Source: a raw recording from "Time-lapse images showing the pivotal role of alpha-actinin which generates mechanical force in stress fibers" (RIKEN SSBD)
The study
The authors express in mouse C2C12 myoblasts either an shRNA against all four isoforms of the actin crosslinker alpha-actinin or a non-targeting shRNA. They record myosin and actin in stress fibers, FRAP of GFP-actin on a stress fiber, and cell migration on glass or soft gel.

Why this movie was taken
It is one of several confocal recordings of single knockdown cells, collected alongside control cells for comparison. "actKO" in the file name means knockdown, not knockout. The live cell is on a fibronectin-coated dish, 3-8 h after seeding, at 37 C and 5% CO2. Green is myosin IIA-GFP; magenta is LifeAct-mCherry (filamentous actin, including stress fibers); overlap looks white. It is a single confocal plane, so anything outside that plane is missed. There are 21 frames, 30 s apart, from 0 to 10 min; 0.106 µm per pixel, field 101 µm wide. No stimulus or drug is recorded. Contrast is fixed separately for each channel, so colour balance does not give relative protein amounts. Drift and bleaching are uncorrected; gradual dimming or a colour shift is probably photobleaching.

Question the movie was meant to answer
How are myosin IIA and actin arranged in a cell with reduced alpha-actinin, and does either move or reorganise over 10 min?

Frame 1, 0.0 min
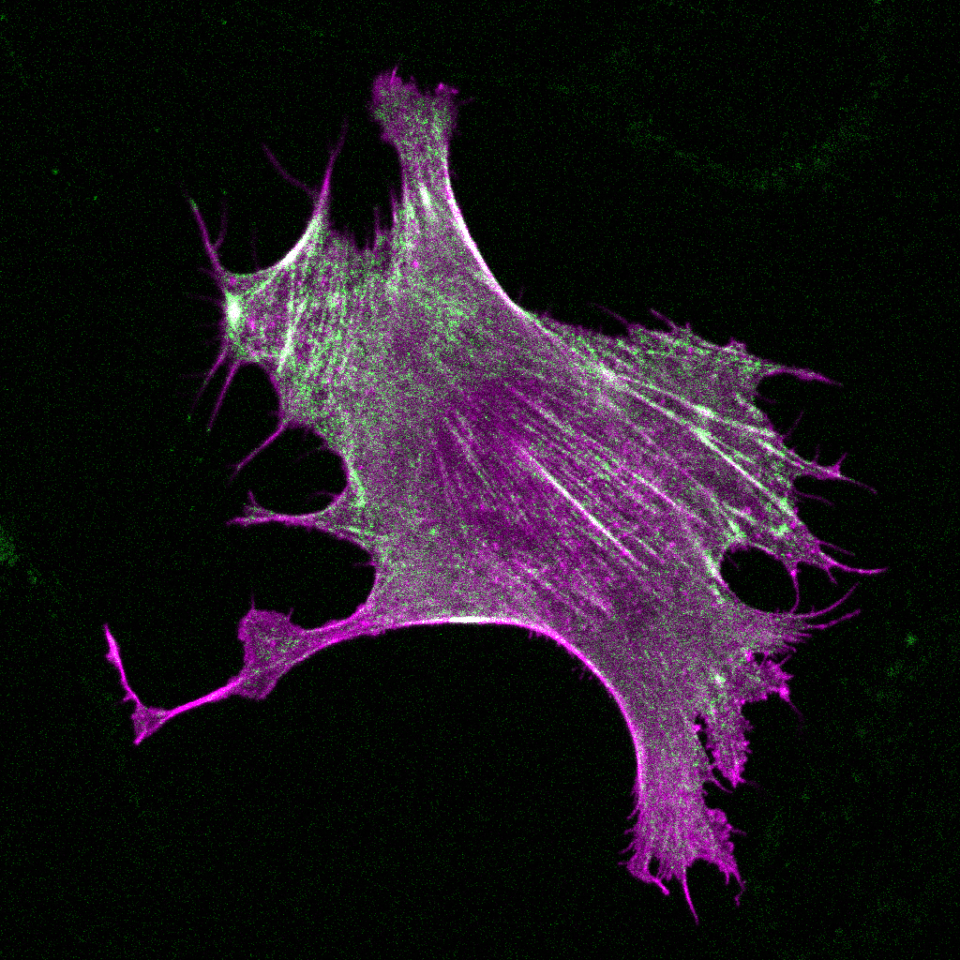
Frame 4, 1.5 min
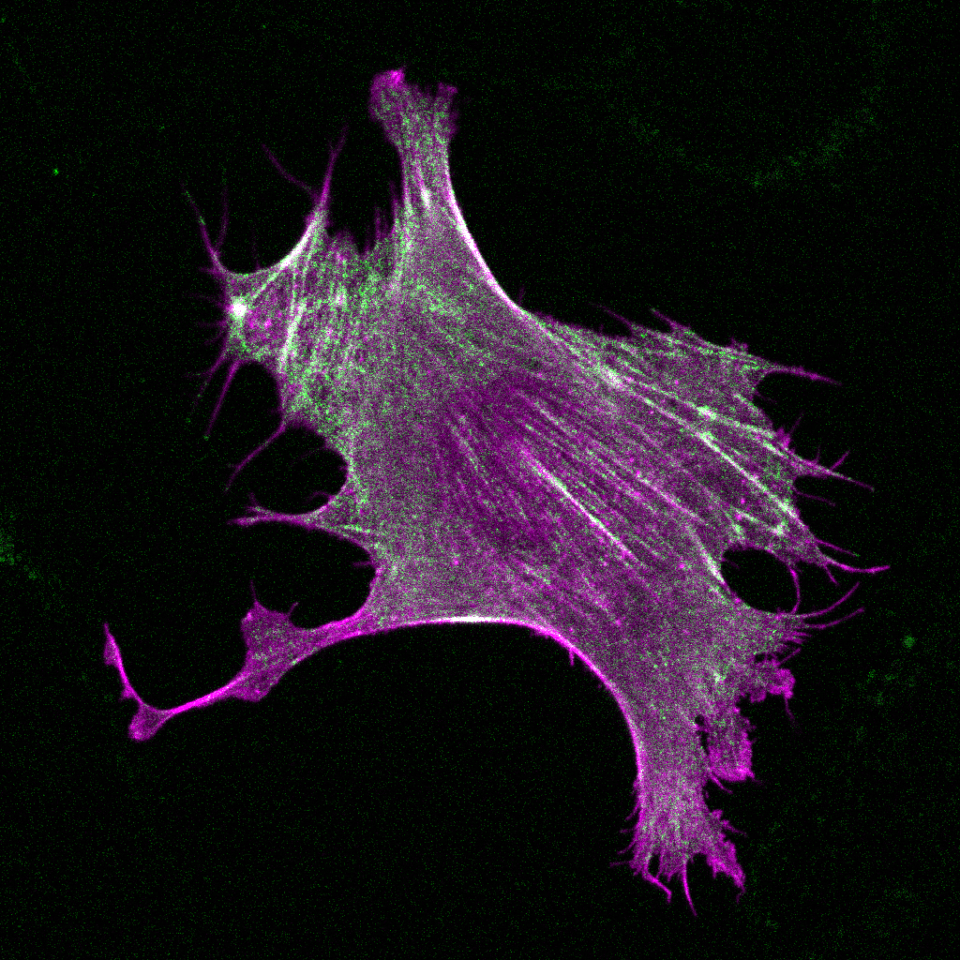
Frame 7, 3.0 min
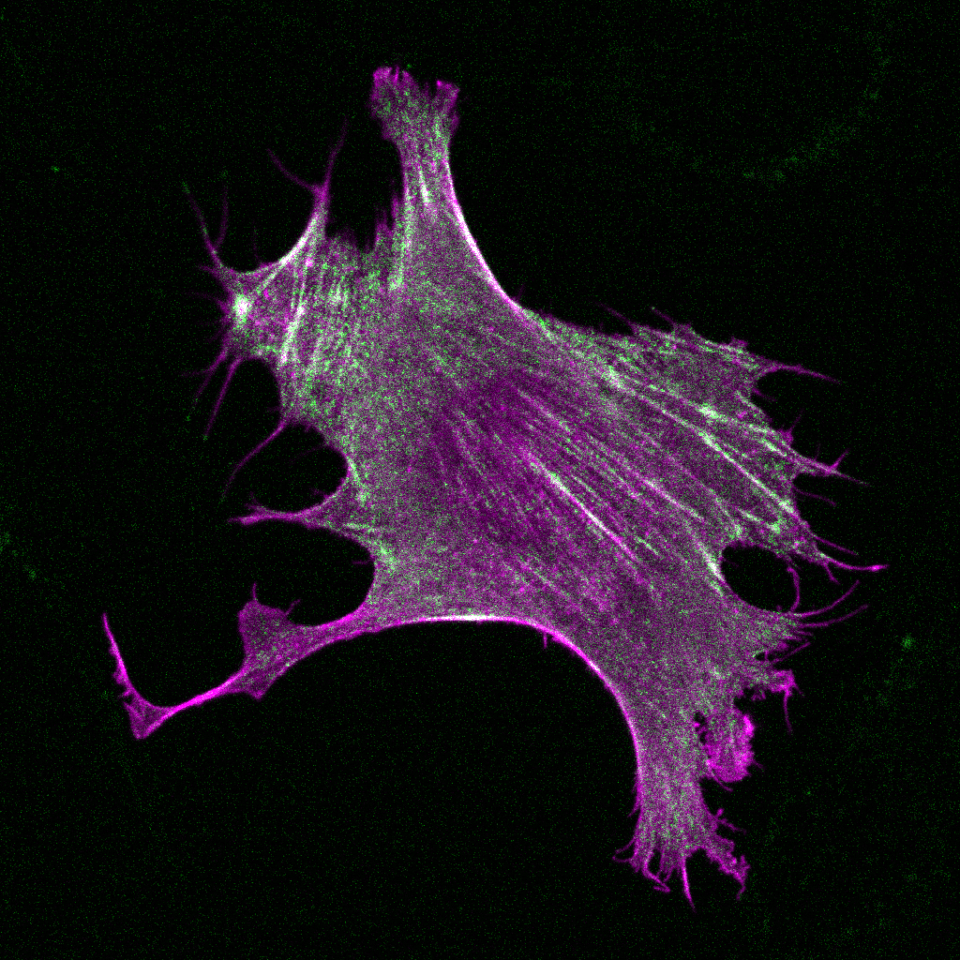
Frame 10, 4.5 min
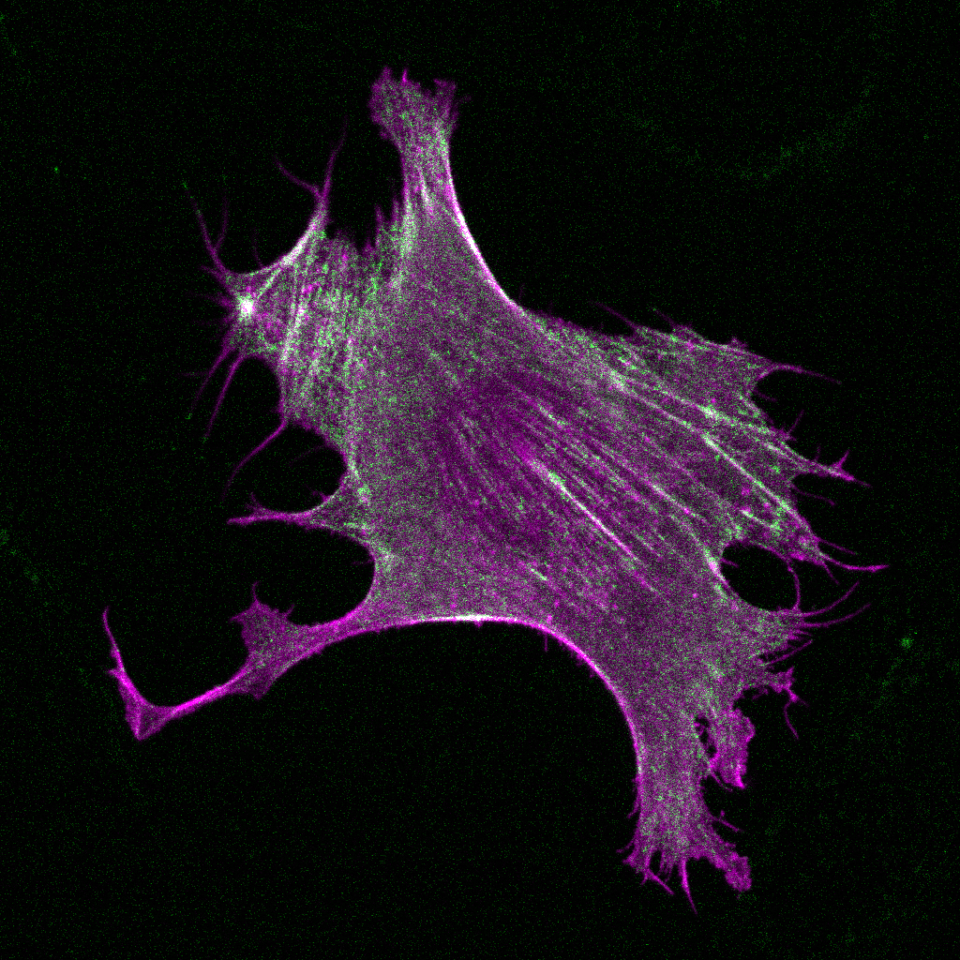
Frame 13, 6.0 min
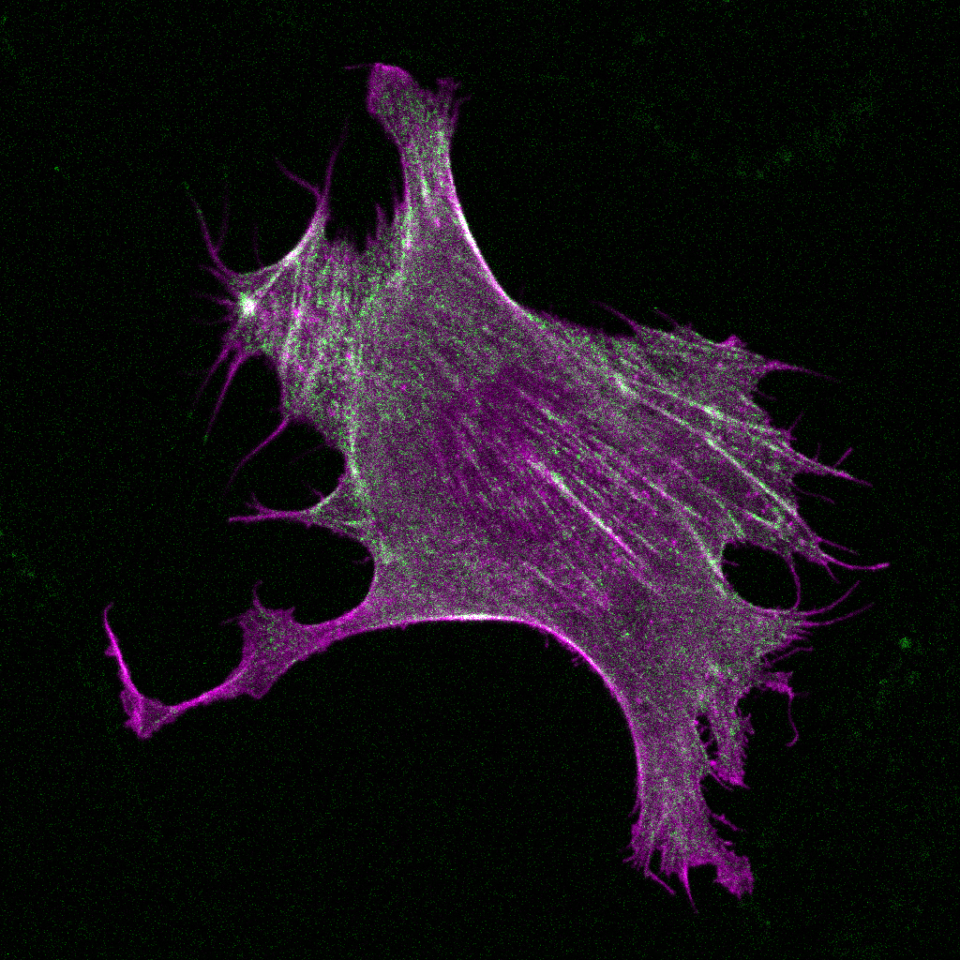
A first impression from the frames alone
Myosin-actin thickenings move outward along standing fibers, and the stretch between two of them shortens. Seen: the thickening at the shoulder travels about 2 µm toward the margin and the next one outward about 1 µm (earlier measurements), with pauses and one small backward slip. The concave arcs stay put. Known: actin and myosin behind advancing edges usually flow rearward, toward the cell centre, and alpha-actinin normally resists slippage inside bundles. Inference: one part of the fiber contracts while a weakly crosslinked part further inward yields. This would be uneven, sarcomere-like slippage and not breakage. Projection of a tilted fiber or merging of neighbouring thickenings could mimic it.

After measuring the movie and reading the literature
One anchored fiber pair shortens, moving knots outward
In one muscle-precursor cell with reduced alpha-actinin, two bright knots on a pair of contractile fibers moved about 2.4 and 1.1 micrometres toward the cell edge in ten minutes as the fibers shortened by about a tenth; why, and whether low alpha-actinin matters, is untested.

What cannot be claimed comes first. Nothing here tests cause: there are no bleach marks, adhesion marker, beads, inhibitor or rescue. The comparison with control cells was uninformative: 3 of 18 hand-picked stretches in three other knockdown cells and 1 of 10 in two controls shorten by at least 10% in both channels, and 13% of arbitrary pairs in the main cell do so too. The claim is therefore limited to one fiber pair in one cell of six.

There, the motion is real. The knot at the shoulder of the right-hand lobe moves 2.1-2.5 µm toward the margin and the next one 1.1-1.2 µm, in actin and in myosin. Image drift makes the absolute values uncertain by a few tenths of a micrometre, but distances between knots do not depend on it. All five measured separations shorten by about 10-14%, including the full 23.6 µm from the shoulder to the margin by 11%, and shifted starting points mostly agree.

The first reader saw one stretch shorten. The measurements show net shortening along the whole path: large displacement inside, half as much midway, and nearly none or slightly inward at the margin. The strain is mostly confined to a few micrometres around the fibers, and the lobe outline changes by only about 1-4% along the same axis, so shrinkage of the whole lobe is not the main cause. The concave arc notch keeps its distance from the far margin, so the distance inward of the shoulder knot must have grown. The simplest reading is a bundle that contracts, is held at the margin and gives way inside. Contraction, holding and yielding are inferred.

Some measurements sit badly with a smooth contraction. Myosin knots first move slightly apart until about 4 minutes while actin knots approach; the outer stretch B-C is shortest at 6 minutes and then partly recovers. The segment inward of the shoulder could not be tracked, and the channels disagree on a neighbouring central fiber, which is not counted. A change of tilt in the single plane is not excluded.

Flow of myosin and actin along stress fibers is known, also in unmanipulated cells, at similar speeds and even toward the periphery after RhoA activation stops. The review by the probable authors reports that alpha-actinin depletion speeds it up; their paper could not be opened. What is left as new is small: convergence near one margin end instead of mid-fiber, in a single case.

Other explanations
1. One short stretch slipping unevenly, sarcomere by sarcomere (first reader): about 10%. For: the two channels differ early and B-C pauses; KD_2 has a shortening stretch beside a lengthening one. Against: the net shortening is similar in all five separations.
2. Whole-cell or lobe shrinkage: about 8%. For: the left-lobe node moves inward about 2.5 um, and outline distances along the axis do fall by 1-4%. Against: that is well below the fiber's 11%, and tracks 4.7-6.3 um off the fiber show little strain. It may contribute a minor share.
3. Stage drift: cannot change separations; it matters only to absolute displacements, which are therefore less certain.
4. Focus or tilt projection: about 5%. Sharpness is stable, but without a z-stack a changing tilt is not excluded.
5. Exchange or fusion of material mimicking motion: about 7%. Tracks are continuous, but LifeAct and myosin turnover means filament sliding is not shown.

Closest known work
Nearest opened: PMC11347286 (passages). Same: accelerated myosin and actin flow along stress fibers after alpha-actinin depletion, probably the same dataset. Differs: passages read give no outward direction or knot-to-knot strain. What is left as new: only that in this one fiber pair the convergence lies near a margin end.
PMC9958379: tried, not openable; probable source.
PMC5477492 (opened, passages): kymographs of myosin puncta moving along fibers, about 1 to over 3 nm/s under optogenetic RhoA activation, and toward the periphery on relaxation, so outward motion along fibers is already in print. No alpha-actinin loss.
PMC8391736 (opened, passages): flow in wild-type U2OS fibers toward the fiber centre, so such flow needs no knockdown.
PMC3749209 (opened, passages): spontaneous local elongation and thinning of stress fibers; relevant to an inner part giving way, but thinning was not shown here.
PMC10227020: simulation, not opened.

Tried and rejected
Green background debris as drift reference: faint, inconsistent, does not confirm the drift. Phase correlation (a check failed on an argument; a check worked, same general direction). Automated corner pairing across movies missed the A-B case, so its statistics are not used. Tracking inward of A: channels disagree. Ridge contrast as a thinning test (A-B 0.55 to 0.15 of cell mean, arc-A 0.42 to 0.32): the sampled line was static while the fiber moved, so unreadable. Central fiber as a second case: channels disagree at its outer end. Hand-picked pairs as a group comparison: selected by eye, no better than chance.
Processing check: resizing from 1024 to 960, gamma 0.8 and 8-bit display cannot create different displacements along one fiber. Saturation is 0.3% of pixels; bleaching to about 70% lowers track quality but does not shift peaks systematically. Single-plane sampling could matter (rival 4). No repeated frames. Template updating can creep, but jittered seeds and kymographs agree on direction.

